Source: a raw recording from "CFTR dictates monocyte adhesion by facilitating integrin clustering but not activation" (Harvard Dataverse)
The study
The authors ask how CFTR, the channel mutated in cystic fibrosis, affects monocyte adhesion and the integrins involved. The flow-chamber recordings cover three experiment days, with or without the chemokine CCL2 and with 0, 10 or 50 µM CFTR inhibitor.

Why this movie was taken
It is one of many fields recorded to compare monocyte behaviour under flow between conditions; 'Adherence' names the assay, not what each cell does. Monocytes (source not recorded for this assay; human blood monocytes elsewhere in the study) are in a chamber the paper describes as coated with P-selectin and ICAM-1. Inhibitor compound and timing are not recorded; no addition during the movie is recorded. Single transmitted-light view with DIC-like relief, no fluorescence; integrins are not labelled. Dark bands at top or bottom appear to be channel walls. Flow is inferred to run right to left; shear stress and time since perfusion began are unknown. 512 x 512 px, about 0.97 µm per pixel (inferred). 30 raw frames, 0.1 s apart (inferred rate), 0 to 2.9 s, so slow changes may not show. Fixed contrast, no registration or shading correction. Cell density differs between fields.

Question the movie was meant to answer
With CCL2 and 10 µM CFTR inhibitor present, how do monocytes behave on the coated surface under flow: which, if any, stay in place, and which move, and how fast?

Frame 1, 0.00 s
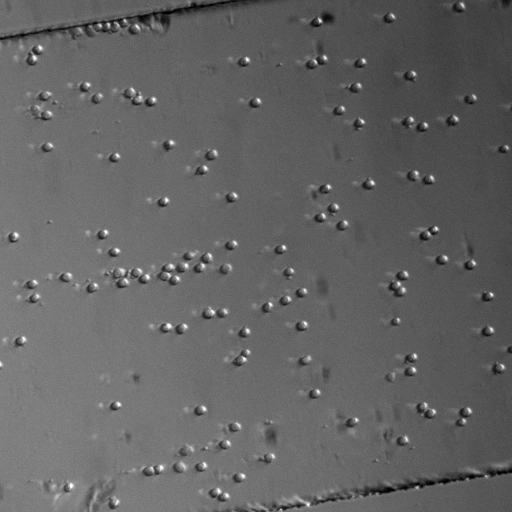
Monocytes are being carried over a surface that mimics inflamed endothelium. In leukocytes generally, PSGL-1 forms brief bonds with P-selectin that slow a cell into rolling, while the integrins LFA-1 and Mac-1 bind ICAM-1. CCL2, acting through CCR2, can switch integrins to a higher-affinity state within seconds, turning rolling into arrest. The experiment asks whether blocking CFTR, an anion channel, shifts that balance. With no untreated field here, this movie can only show how these cells behave, not what the inhibitor changed.

At this moment roughly a hundred monocytes lie sharply defined in about one focal plane, which suggests most are at or very near the coated surface. They are about 11 µm across, and nearly all are still round, so most have not visibly spread; round cells could be rolling, freshly arrested or merely settled. A few in the downstream half look broader and paler, perhaps flattened or damaged, and some cells carry small surface bumps. Many sit singly, others in pairs or in rows running roughly along the channel. Such rows could come from attached cells helping to capture others downstream, as known for other leukocytes, but chance or local coating could also produce them. The pale spot beside most cells is probably an optical ghost, not a membrane tether. Which cells are held and which are moving cannot be read from one frame.

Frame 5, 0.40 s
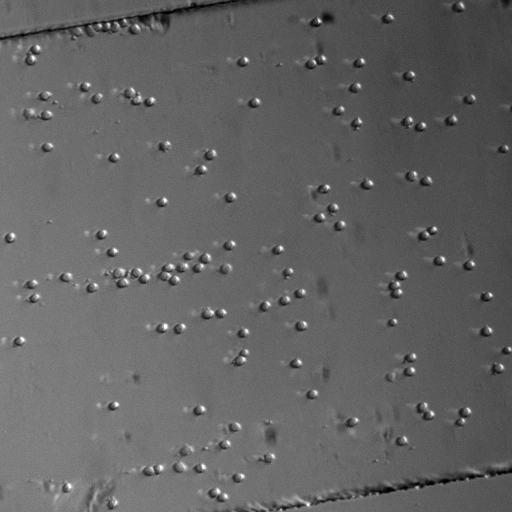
The monocytes on the surface fall into two main groups: held cells and slow rollers. Many singles and pairs creep downstream by about 1-2 µm in 0.4 s, roughly 3-4 µm/s, and a few reach about 10 µm/s. Because neighbouring cells and surface marks stay put, this is not stage drift. Such slow travel in contact with the surface fits rolling, with P-selectin bonds probably breaking at the rear as new ones form ahead, though rotation is not clearly resolved. Unbound cells are also passing: at 0.20 s one leaves only a faint streak more than 400 µm long, about 4 mm/s, and is not captured.

One monocyte near mid-field, just upstream of the centre, behaves differently. It is smeared at first, jumps nearly 7 µm in the first 0.1 s (almost 70 µm/s), then slows sharply to about 5 µm/s. New tethers to the surface probably braked it, but it has not stopped.

Most cells in the long row and several others, mainly in the downstream half, show no measurable shift. Integrin-ICAM-1 bonds could hold them, but 0.4 s cannot separate firm arrest from a pause between rolling steps.

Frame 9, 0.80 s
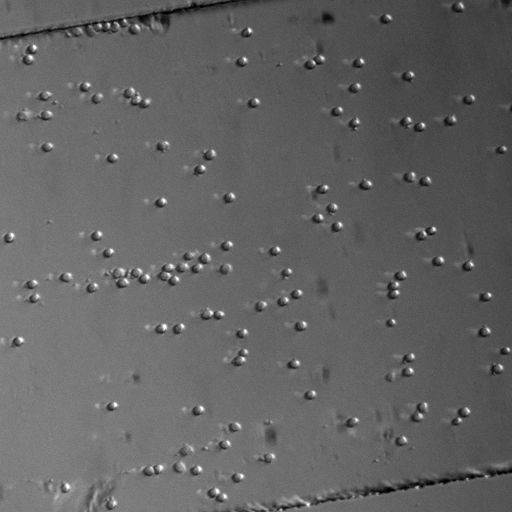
One monocyte near the channel wall loses its hold and is recaptured downstream. It creeps at only about 2 µm/s up to 0.50 s. At 0.60 s it leaves a faint image at its old place and a streak running almost to its new one, and by 0.70 s it sits nearly sharp about 65 µm farther along. The flight therefore took less than one exposure, at roughly 1 mm/s. It then creeps only about 1 µm in the next 0.1 s. The speed suggests its last load-bearing bonds broke and the flow carried it close to the surface, until new bonds, probably PSGL-1 to P-selectin, formed and braked it. Its earlier slow creep was therefore not secure adhesion.

In a pair on the upstream side, the lower cell makes a smaller step of roughly 8 µm in 0.2 s, passing below its nearly stationary partner, so attachment strength differs between touching cells.

Most others keep creeping at about 2-5 µm/s, a few at 8-14 µm/s. Much of the long row remains in place, now for 0.8 s, which favours firmer adhesion, though it does not identify integrins as the anchor.

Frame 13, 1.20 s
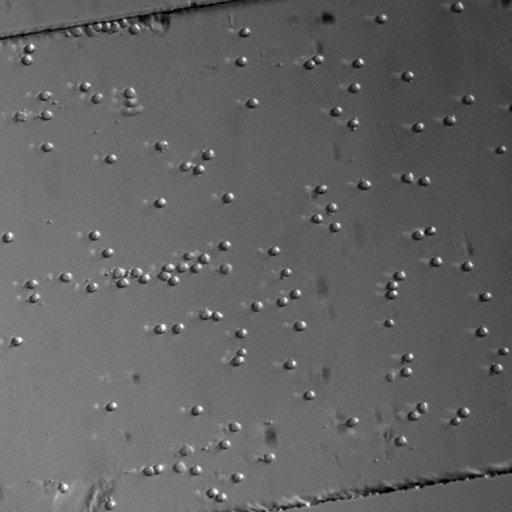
Adhesion fails for one rolling monocyte, and the surface recaptures it far downstream. In a pair on the upstream side, one cell had been creeping at about 3 µm/s, like its partner. At 1.00 s only a half-strength image remains at its place, with a streak leading downstream; at 1.10 s the place is empty and the streak continues, parallel to the flow, to a blurred cell in mid-channel. The two streaks join end to end, so this is almost certainly the same cell, carried about 210 µm in little more than 0.1 s, well over 1 mm/s. Its bonds probably gave way together under drag.

By 1.20 s the traveller is nearly sharp, just downstream of a slow cell and almost touching it. That is consistent with capture aided by an attached leukocyte, though P-selectin alone would suffice. A cell torn loose is thus not lost: it can tether again within about two hundred micrometres.

In a three-cell cluster, the lower two smear downstream by 1.20 s beneath a nearly fixed third; whether they are escaping or pivoting is unclear.

Elsewhere, rolling continues at about 3-4 µm/s, a few cells near 10-12. Much of the long row has now held for 1.2 s.

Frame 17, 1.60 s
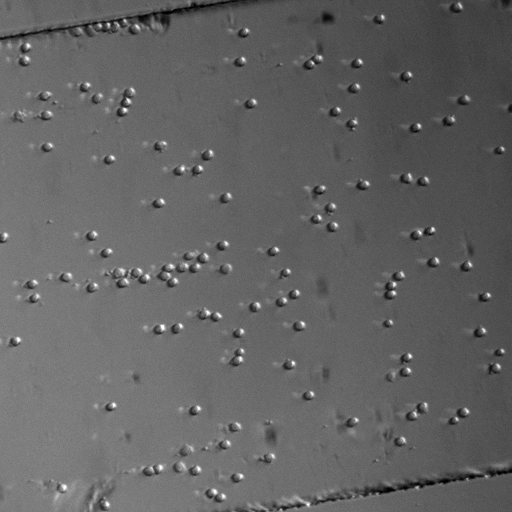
Cells that lost some grip now regain it, and I see no monocyte detach completely. The three-cell cluster settles the earlier doubt: its lower two cells were pivoting, not escaping. By 1.30 s both are sharp again and strung from the fixed upper cell, slanting downstream. The lowest creeps only about 2 µm more, slowing as it goes. Cell-cell contact with that anchored neighbour probably restrained them, though new bonds to the surface could also have done so.

In mid-channel, the recaptured monocyte pulls away from its slower neighbour. It moves at roughly 25 µm/s until 1.40 s, then about 10 µm/s, so it is still decelerating. A growing number of P-selectin bonds would explain that. A small bead trails on its upstream side and travels with it, perhaps a bleb or the end of a membrane tether. The widening gap shows that the neighbour is not holding it firmly.

Two unbound cells cross the field at 1.40-1.50 s at about 4 mm/s, seen only as faint streaks, and neither is captured; contact with the surface, not mere passage, is what slows a cell.

Elsewhere most rollers keep to about 2-6 µm/s, with several at 8-14. Much of the long row has now held for 1.6 s, although cells on its edge slip about 1 µm.

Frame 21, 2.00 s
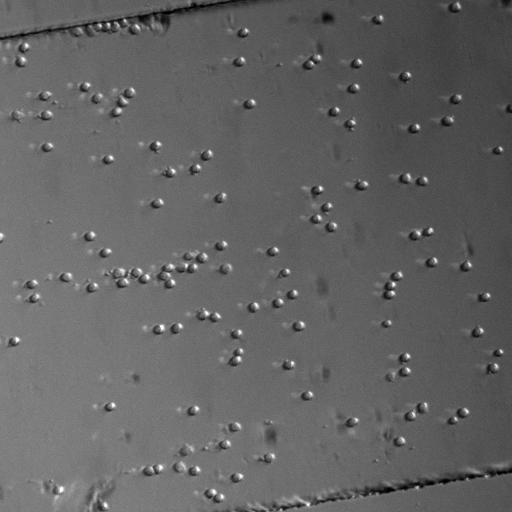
Adhesion is giving way in bursts as well as in slow rolling. The monocyte recaptured in mid-channel slips again: it is smeared at 1.70 s and has braked about 8 µm downstream by 1.80 s. It then creeps only about 1 µm more to 2.00 s, while its neighbour moves 1-2 µm. Probably a cluster of bonds broke and others soon took the load; it is slowing, but this is too brief to call arrest. The bead that trailed on its upstream side is no longer seen there, and small bumps show on its downstream side, perhaps turned into view by rotation or left when a rear tether broke. An upstream cell also moves unevenly, covering most of its roughly 8 µm between 1.70 and 1.90 s.

In a three-cell cluster downstream, the top cell stays fixed while the middle and lowest swing about 4 and 6 µm downstream, all still touching. Cell-cell contact may limit their travel, though their own surface bonds could too.

Most rollers keep their earlier pace. The core of the long row has held for 2.0 s, but cells on its upstream edge slip 2-3 µm, so holding strength varies even within the row.

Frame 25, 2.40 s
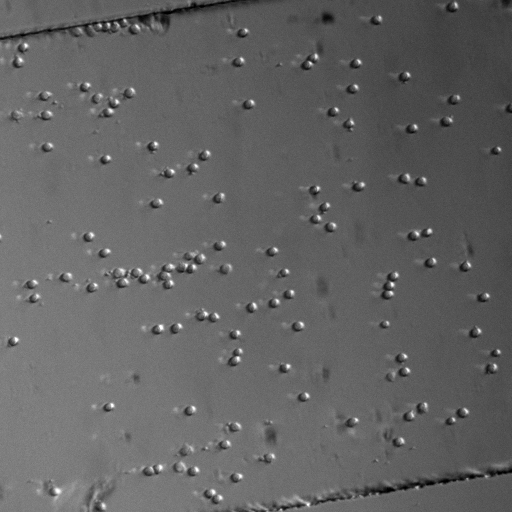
Two monocytes in the downstream three-cell cluster break away from their anchored neighbour. The top cell stays fixed, while the middle and lowest each move about 8 µm downstream, opening a clear gap but still touching each other. The middle cell takes about half of its step in the first 0.1 s, then slows; the lowest keeps going at roughly 20 µm/s. Contact with the top cell therefore did not hold them, which weakens my earlier suggestion that it limited their travel. Both remain sharp and far slower than the freed cells seen before, so surface bonds, probably PSGL-1 to P-selectin, are the likelier brake.

A monocyte in mid-field slips about 5 µm obliquely, partly across the flow, perhaps pivoting on off-centre bonds.

I see no full detachment or new capture. Most rollers keep to about 2-6 µm/s, and the core of the long row has now held for 2.4 s, while cells on its upstream edge still slip 1-2 µm.

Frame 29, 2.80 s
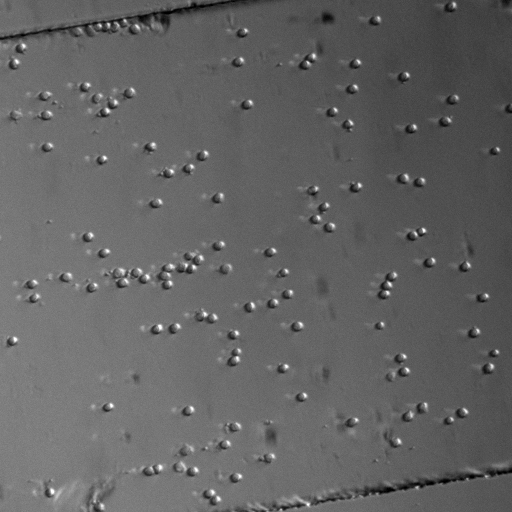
Bonds to the coated surface keep nearly every attached monocyte rolling or held, and I see no full detachment or fresh capture. The two cells that left their anchored neighbour are braking. The middle one now moves only about 1 µm in 0.4 s and the lower about 3 µm (roughly 8 µm/s), probably as more P-selectin bonds share the drag. This supports the surface as their main brake. Meanwhile unbound cells sweep past at about 4 mm/s, leaving faint streaks at 2.60 and 2.70 s, and none tethers.

On the upstream side, the smaller cell of a pair advances about 5-6 µm and closes onto its partner, which rolls only about 1.5 µm. Unequal rolling can thus bring cells together without new capture.

Most rollers still travel at about 2-6 µm/s, with several at 8-14. The core of the long row and several downstream singles have held for 2.8 s. Integrin-ICAM-1 adhesion could explain that, but nearly all cells remain round and durable arrest is unproven. Slow rolling, brief slips and stable holding therefore coexist here; the inhibitor's contribution needs matched controls.

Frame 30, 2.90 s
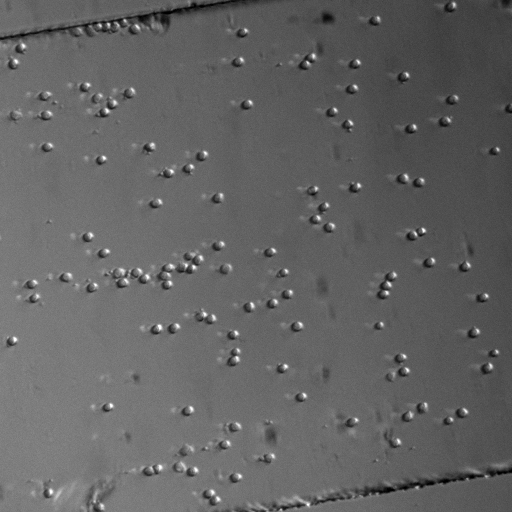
The monocytes stay in contact with the coated surface over this last 0.1 s, and I see no detachment or new capture. Most shift by a micron or less, which is too close to the measurement limit to reveal any change of pace. The two cells that left their anchored neighbour each creep about 1 µm farther, so they are slowed but not arrested. In a mid-field pair, the upstream cell edges about 1 µm toward its nearly fixed partner, again showing that neighbours differ in grip.

The core of the long row shows no measurable shift, so it has held for the full 2.9 s. Across the movie, most monocytes either roll slowly or hold, while a few slip or break free. Rolling probably reflects turnover of P-selectin bonds. Integrin-ICAM-1 bonds could support holding despite the inhibitor, but integrin activation, lasting arrest and any inhibitor effect remain untested here.

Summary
Monocytes stay on this surface only while their bonds balance the drag of flow. PSGL-1 bonds to P-selectin probably support rolling, and integrin bonds to ICAM-1 could support holding, but neither was imaged. Over 2.9 s, most of the roughly hundred cells crept downstream at about 2-6 µm/s, with short bursts at 8-14 or more, while just over a quarter (28 of 103 followed throughout), including the core of the long row, stayed in place.

Failures were rare, and both cells that broke free were caught again. One near the wall let go at about 0.6 s, travelled about 65 µm at roughly 1 mm/s and was held by 0.7 s. Another let go at 1.0 s and was carried about 210 µm, at well over 1 mm/s, to a slow cell in mid-channel, where it braked by 1.2 s, slipped 8 µm at 1.7 s and then almost stopped. Two members of a cluster swung around a fixed neighbour by 1.3 s, broke away between 2.0 and 2.4 s, then slowed. At least seven unbound cells crossed the field as faint streaks at about 4 mm/s without tethering. Rolling is therefore hundreds of times slower than travel after release, which fits braking by surface bonds.

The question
With CCL2 and 10 µM inhibitor, most monocytes roll slowly and a substantial minority hold; a few slip or detach. Comparing 0.00 with 2.90 s shows this best: typical rollers have advanced about 5-17 µm (median 10), while the long row's core and several downstream and near-wall cells have not measurably moved. The frames at 0.50-0.70 and 1.00-1.20 s show release and recapture.

The movie answers the question partly. It separates moving from held cells clearly, but speeds depend on the inferred scale and frame rate, and 2.9 s cannot prove durable arrest. It cannot show what CCL2 or the inhibitor changed. Other fields of the same condition differ widely, with about two thirds of cells held in one and over nine tenths in another, so one field cannot stand for the treatment.

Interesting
1. Held cells concentrate in the downstream half (24 of 28), while nearly all upstream cells roll. Uneven coating, neighbour-assisted capture or longer exposure to activating signals could explain this. I am sure of the pattern here, not its cause, and two other fields of this condition do not show it, so it is probably local. Reversing flow and staining the coating would test it.

2. Recaptured cells can become nearly stationary. The wall cell moves about 3 µm from 0.8 to 1.6 s, then only about 1 µm by 2.9 s; the mid-channel cell also nearly stops after its slip. Bonds may accumulate, perhaps including integrins: in neutrophils, P-selectin contact alone can activate nearby β2 integrins in under a second (PMC9692129), so this need not reflect CCL2. I am confident of the slowing, but with only two cells, not of its mechanism. Longer recordings with P-selectin-only coating or integrin-blocking antibodies would help.

3. A few held cells look broader and paler than the rest. They could be early spreaders, damaged cells or another cell type; confidence is low. Viability, CD14 and actin staining, plus interference reflection imaging of contact area, would distinguish these.

